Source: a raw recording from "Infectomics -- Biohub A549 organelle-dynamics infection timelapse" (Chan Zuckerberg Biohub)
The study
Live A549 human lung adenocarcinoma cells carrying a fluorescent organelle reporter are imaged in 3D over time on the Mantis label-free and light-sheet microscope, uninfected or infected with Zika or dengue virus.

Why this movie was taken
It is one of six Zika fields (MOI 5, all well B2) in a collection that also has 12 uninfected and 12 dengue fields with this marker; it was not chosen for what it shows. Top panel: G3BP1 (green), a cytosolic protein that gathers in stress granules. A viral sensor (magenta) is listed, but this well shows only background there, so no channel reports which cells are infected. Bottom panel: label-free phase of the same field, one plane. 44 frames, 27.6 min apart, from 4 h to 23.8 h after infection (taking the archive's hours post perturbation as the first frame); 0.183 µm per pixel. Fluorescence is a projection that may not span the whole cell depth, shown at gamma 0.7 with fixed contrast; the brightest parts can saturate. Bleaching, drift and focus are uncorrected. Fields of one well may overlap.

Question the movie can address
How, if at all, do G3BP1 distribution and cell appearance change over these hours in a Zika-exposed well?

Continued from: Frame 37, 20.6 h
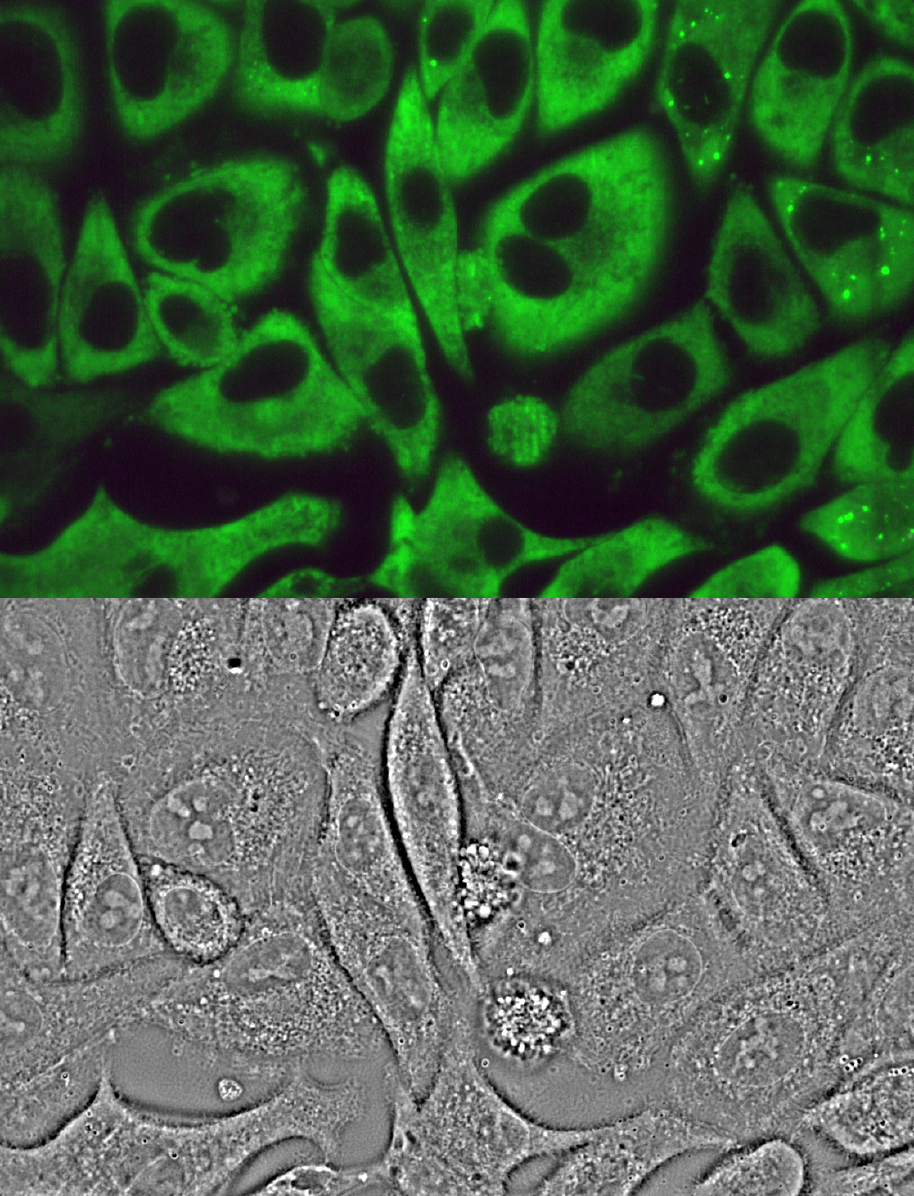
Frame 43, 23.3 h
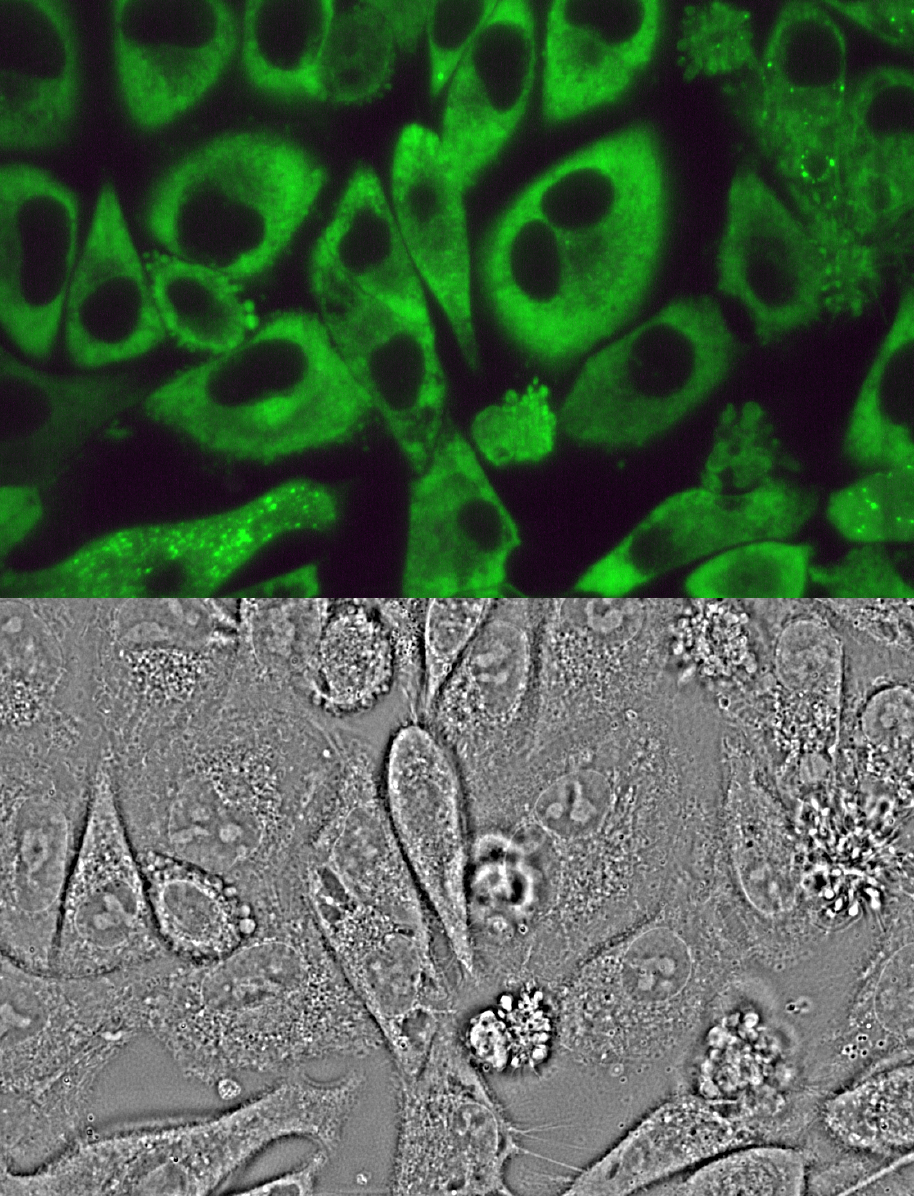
Death now overtakes most of the early granule responders. The right-edge cell, spread with large granules at 20.6 h, is a heavily blebbed sphere by 21.0 h. The upper-right elongated cell follows by 21.5 h, and the broad lower-right cell, smooth since its granules resolved, collapses abruptly between 22.9 and 23.3 h. Five of six early responders have now died, roughly 3 to 8 hours after granules appeared. The sixth, the spindle cell's former junction partner, survives with a few granules, so they do not fix a cell's fate; nor must they persist until death. Blebbed remnants that retain G3BP1 still fit apoptosis, probably driven by the underlying stress, with infection unproven.

Recruitment continues: the lower-left cell fills with fine puncta by 21.5 h and keeps them, and the lower right-edge cell remains speckled. The cell to the right of the dead elongated one, smooth at 21.0 h, gains puncta by 22.9 h, some ringing a rounded G3BP1-poor body, perhaps a vacuole or an engulfed fragment. The merged cell stays smooth, and the smooth narrow cell loses its upper process. The end-to-end daughters develop G3BP1-poor gaps, perhaps vacuoles, and the compact left daughter blebs again, reviving possible damage there. The remnant beside the merged cell loses its G3BP1 signal, through lysis or lifting out of focus.

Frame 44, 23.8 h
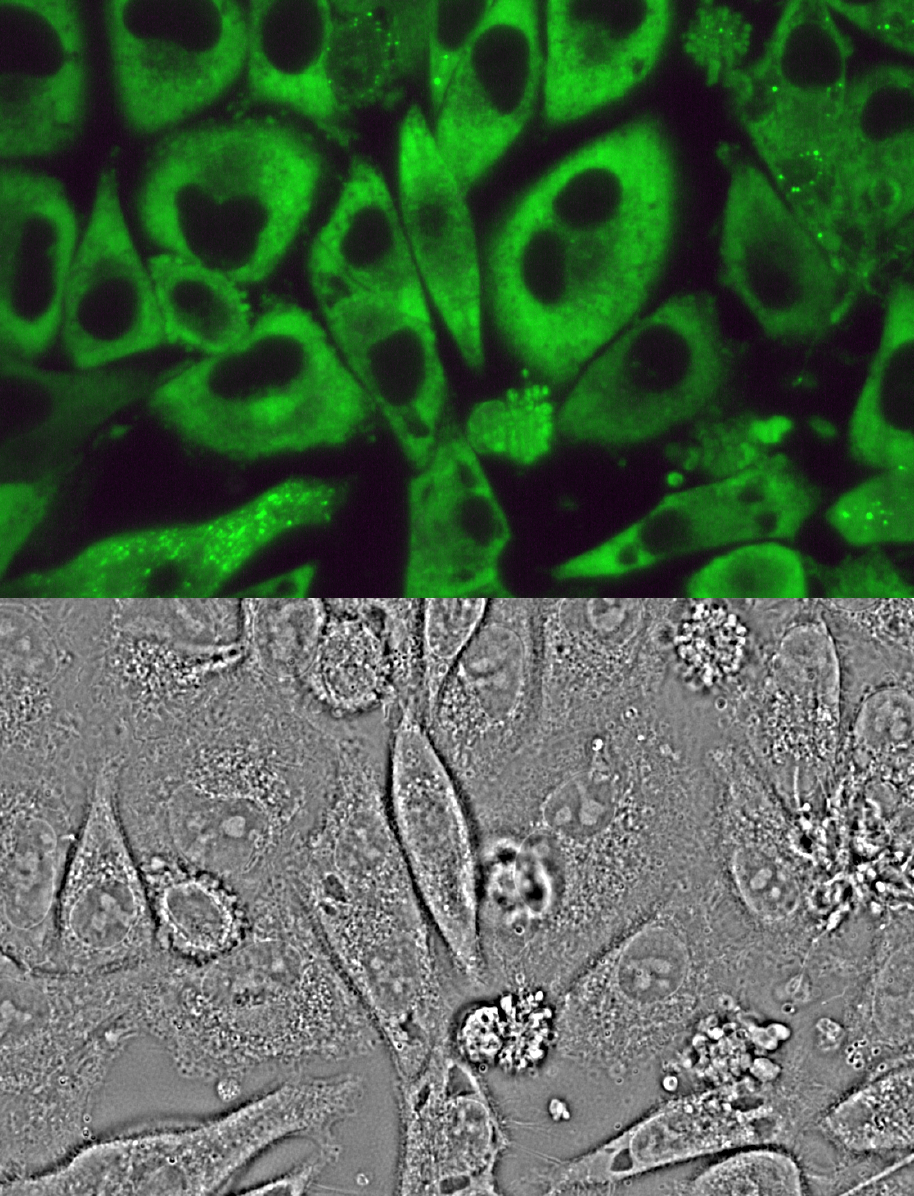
Vacuolation now spreads, joining granule formation and death as a sign of distress. The elongated cell at the lower right, largely free of cavities at 23.3 h, acquires several rounded G3BP1-poor gaps, and the cell below the end-to-end daughters gains one beside its nucleus. Clear cavities in phase match some of these, supporting vacuoles over focus changes. In other work Zika drives massive vacuolation with paraptosis-like death [cited in PMC8835863], but macropinosomes or lysosomes could look similar, and infection remains unmarked.

Blebbed remnants at the right break further into scattered pieces and strands, some still holding G3BP1, as expected when apoptotic bodies separate; the one below the merged cell stays compact.

The lower-left cell keeps its granules, and the upper-right neighbour still has puncta around a rounded, G3BP1-poor body. The spindle cell's former junction partner also retains a granule or two. Sharp puncta appear in a rounded, dim, blebbing cell at the upper edge, where granules are hard to tell from condensing blebs. The smooth narrow cell draws its blunt upper end into a point, so it still remodels its shape. The merged cell and many others stay smooth: the field ends divided, with no uniform G3BP1 response.

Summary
G3BP1 binds mRNA in the cytosol and condenses with it into stress granules when translation stalls. From 4 to about 13 h, the A549 cells keep G3BP1 diffuse while they migrate, round up, divide and respread, and G3BP1 enters the nuclear space only during mitosis. From 13.7 h, the spindle cell and its junction partner form granules, and scattered cells follow through 16.0 h, often beside neighbours that stay diffuse. By 18.3 h the granules dissolve in three of these six cells; one forms them again by 19.7 h. Between 18.7 and 23.3 h, five of the six round up and bleb while retaining G3BP1, and several fragment, which fits apoptosis; the junction partner survives with a few granules. New responders appear through 22.9 h, and some survivors develop vacuole-like cavities. At 23.8 h, granule-bearing cells, remnants and smooth, spread cells coexist. Viral RNA sensed through PKR could explain the staggered stress. In A549 cells RNase L can also produce small G3BP1 foci without PKR [PMC7008361], and the movie shows neither infection nor either pathway.

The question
The movie answers this partly. It clearly shows that G3BP1 distribution and cell appearance change in a Zika-exposed well: G3BP1 is diffuse at 4.0, 8.1 and 11.8 h, punctate in some cells at 13.7–16.0 h, dispersed again in half of those responders by 18.3 h, and varied from cell to cell at 23.8 h. Blebbing deaths run from 18.7 to 23.3 h, with vacuole-like cavities clearest at 23.8 h. In the frames compared, three uninfected fields from the same experiment show no comparable rise in puncta and no such wave of death, while two other fields of this Zika well also gain granules after about 15 h. This favours exposure over imaging stress, crowding or reporter level alone. Yet each condition is one well, the fields may overlap, infected cells are unmarked, and the deaths precede the roughly 48 h usually reported for Zika apoptosis in A549 cells [PMC8835863]. Infection staining and replicate wells are needed. Focus shifts and projection depth limit granule counts.

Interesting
1. Granules often precede death even when they dissolve first. Five of six early responders die about 3–8 h after granule onset, so granules may mark damage that outlasts the translation block, but the sixth survives with granules to 23.8 h. The sequence is clear, its cause is not. Track many infected and control cells with a caspase reporter, and repeat with PKR, RNase L or G3BP1/2 knockout.

2. Two sister cells, separated since about 13.7 h, merge by 16.0 h into a binucleate cell that stays smooth and alive to 23.8 h. Their traced common origin makes late cytokinesis failure far likelier than virus-induced fusion; I am confident of the merger, less so of what caused the failure. A midbody and membrane marker would test this, and counting such failures in uninfected wells would show whether infection matters.

3. Late cavities and granules only partly favour different cells: at 23.8 h most vacuolated cells are smooth and the granule-filled lower-left cell lacks obvious cavities, but one upper-right cell carries granules around a rounded, cavity-like body. Heavily infected cells might suppress granules while remodelling ER. Confidence is low with so few cells. Stain for viral protein, double-stranded RNA, ER and lysosomes after imaging.

